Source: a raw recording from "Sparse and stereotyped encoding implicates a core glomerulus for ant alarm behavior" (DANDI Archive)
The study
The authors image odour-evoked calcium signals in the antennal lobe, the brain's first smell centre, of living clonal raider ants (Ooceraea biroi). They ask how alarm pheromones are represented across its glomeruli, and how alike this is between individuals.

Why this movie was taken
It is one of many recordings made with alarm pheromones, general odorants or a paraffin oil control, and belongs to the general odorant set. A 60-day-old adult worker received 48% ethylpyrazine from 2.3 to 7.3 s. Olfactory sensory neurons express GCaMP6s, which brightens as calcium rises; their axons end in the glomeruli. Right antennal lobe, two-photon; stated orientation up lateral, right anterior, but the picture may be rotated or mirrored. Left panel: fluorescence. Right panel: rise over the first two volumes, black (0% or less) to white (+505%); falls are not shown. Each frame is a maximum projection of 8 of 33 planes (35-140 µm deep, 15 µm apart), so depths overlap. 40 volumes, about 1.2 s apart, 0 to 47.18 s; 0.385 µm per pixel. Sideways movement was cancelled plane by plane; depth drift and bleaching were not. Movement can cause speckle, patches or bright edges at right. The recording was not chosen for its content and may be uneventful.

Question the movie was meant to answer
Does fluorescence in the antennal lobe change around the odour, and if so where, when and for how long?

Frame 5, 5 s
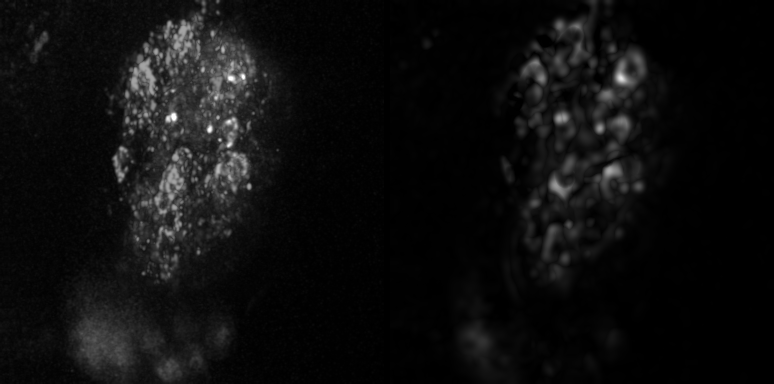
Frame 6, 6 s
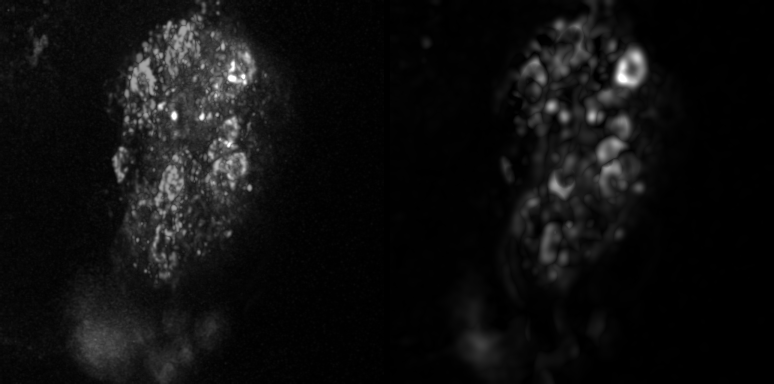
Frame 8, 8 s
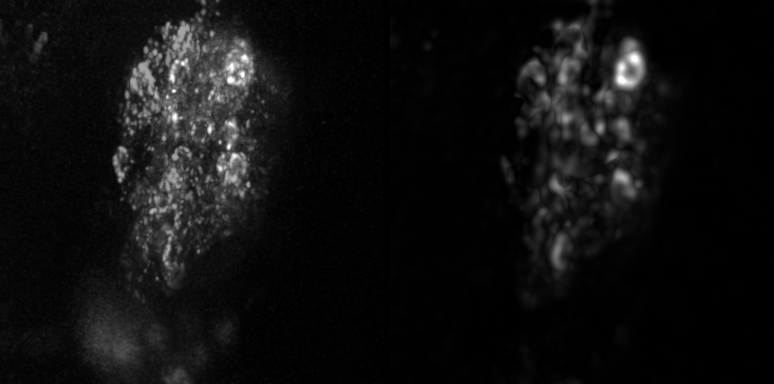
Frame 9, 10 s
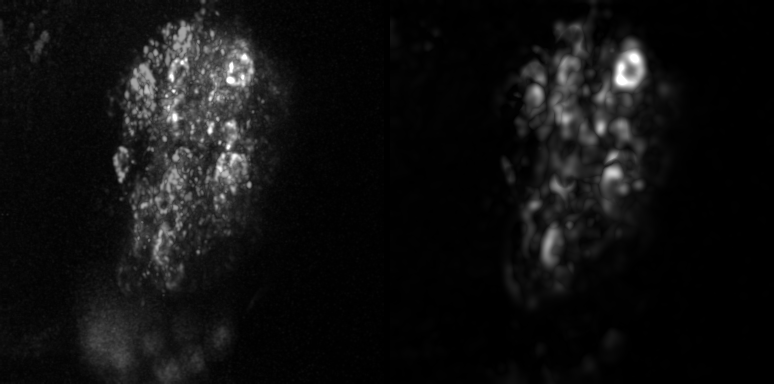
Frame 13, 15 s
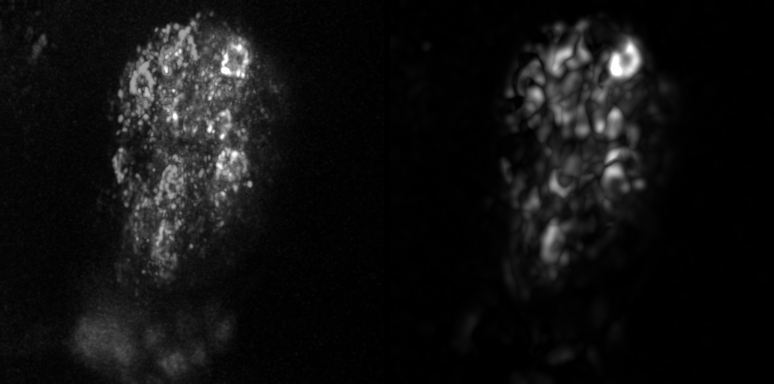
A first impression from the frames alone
Sensory-terminal calcium appears to stay raised for about 40 s after a 5 s ethylpyrazine pulse. Seen: this neuropil is the strongest rise from 5 s to about 42 s and is still bright at 47 s, through several displacements and in near-resting positions. Established: GCaMP6s decays slowly, but a brief calcium load alone should mostly be gone within several seconds. Inference: continued firing, odour retained around the antenna, slow receptor deactivation or slow terminal calcium extrusion. Depth drift affects its size, but a single fixed displacement does not explain persistence in both positions.

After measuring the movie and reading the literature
Ant smell signal long outlasts the odour pulse
After five seconds of a strong pyrazine smell, one spot in the ant's smell centre stayed bright until recording ended about 40 seconds later, in all four recordings of this odour from three ants, though we cannot tell whether the nerve cells kept responding or the smell simply lingered.

Tests that would decide the cause are missing: no paraffin oil movie, no lower dose, no odour measurement, no spikes, and only a projection of 8 of 33 planes. What follows is about persistence, not mechanism.

Ethylpyrazine reaches this ant for five seconds, yet one glomerulus-sized ring at the lateral-anterior edge of the antennal lobe stays bright to the end. The mapped rise is 4% at 3.6 s, 241% at odour off, 335% at 13 s, 282% at 34 s and 177% at 47 s.

Depth is the obvious worry. The lobe jumps at 5 s and never returns exactly: similarity of the other tissue goes 0.97, 0.59, then 0.83-0.85. In the six best-matched late frames the ring is +165% in raw fluorescence, and none of 237 control discs reaches it (median +20%). Baseline landmarks are then back in focus, and the ring, absent at 2 s, is plain. Many other bright sites fade as the lobe moves back and should not be trusted.

The tail recurs in four of four ethylpyrazine movies from three ants, with no control disc reaching the site in any map. Two are well matched for movement, the main one partly, and 16004277 poorly, with saturation. Two results go against a simple reading: in 15991605 the left panel barely changes (+8%), presumably because the plane is hidden by brighter ones, and the mapped site dips to 33% during one displacement. That the sites are one glomerulus is inferred from position. In the first ant propionic acid gives at most about 33% at the aligned site.

Could processing make this? The map takes the largest rise among planes, which biases everything upward, but control medians are only 2-25% against 128-465% at the site. It can mix depths, so amplitudes and decay constants are unsafe; persistence is not explained by it.

The mapped signal is higher at 12-16 s than at odour off in four of four movies, but only 15991044 has most of its rise after offset (105 to 290%) in near-still tissue. This suggests continuing drive rather than indicator decay alone (inference). At 48%, lingering odour is the simplest source; slow receptor deactivation is the more interesting. In 15991044 all nine sites are sustained, favouring lingering odour; in 16004277 five of six other sites fall, favouring the reverse, but with drift.

The source paper could not be opened. The group's follow-up measures peaks after odour off and notes one slow decline, for another odour. The nearest opened paper reports minutes-long fly receptor responses after half-second pulses. What is left as new is the ant, the site and its repetition; the mechanism is undecided.

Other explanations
1. Depth drift or projection making the tail at the main site (about 4%). For: jump at frame 5; match never exact; in 15991605 the site dips to 33% at frame 30 when similarity falls to 0.78; secondary sites in main fall as the lobe moves back (site 81,230: 339 to 94%). Against: 0 of 207-237 control discs per movie reach the site in the map; two movies well matched.
2. Odour retained after valve closure (about 42%). For: 48% dose; site climbing after offset; all 9 responding sites of 15991044 are as high or higher late (ratios 0.99-1.88, though its frame 1-2 baseline sits at another position and inflates weak sites). Against: 5 of 6 sites in 16004277 fall to 0.21-0.68 while the main site rises, but drift and saturation confound this. Odour not measured.
3. Slow receptor termination (about 28%). For: fly precedents. Against: no spikes, no lower dose, no fast-decaying odour at the same site.
4. Slow calcium extrusion, buffering or indicator saturation (about 22%). For: strongest site has a long tail. Against: climb after offset.
5. Bleaching, autofluorescence or non-odour response (about 4%). Bleaching lowers signal; propionic acid gave little at the aligned site; but no paraffin oil control here.

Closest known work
Nearest opened: PMC4735300 (Boyle 2016, Drosophila). A 0.5 s pulse of some odorants drives Or42b neurons for minutes, receptor- and odour-specifically; it likens this to a class of 'pyrizine' ligands for Or33a and Or59b, citing Montague 2011 (PMC3116233, not in the collection; known only through that citation). Same: insect receptor neurons outlasting a pulse by tens of seconds. Differs: fly, spikes, lower dose, and residual odour argued against. Left as new: only the species, the glomerular site and its recurrence in 3 ants, as calcium and with residual odour not excluded.
PMC5960692 (passages opened; Drosophila): prolonged post-odour calcium in receptor-neuron axons. Same compartment; differs in species, indicator and 10 s pulse.
PMC11265976 (passages opened): same ant line and method; slow decline for 3-hexanone in one glomerulus.
PMC4994068 (search abstract only): sustained fly receptor responses and presynaptic GABA.

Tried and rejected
Left-panel test in 15991605 fails: the site is only +8% raw and 7 of 234 control discs match it, although 0 do in the map; I infer the responding plane is hidden under brighter planes in the projection. In 15991044, 2 of 207 raw control discs equal the site, so it is not unique in raw fluorescence there (a second bright site is visible). Site-by-site decay comparison in main: rejected, secondary sites track the displacement. Amplitude in 16004277: saturated and drifting. Propionic acid and 4-methyl-3-heptanone as fast-decay controls: dominated by movement, so no clean returning response calibrates the decay. Two guessed paper ids failed or were unrelated. First script failed on a missing module.

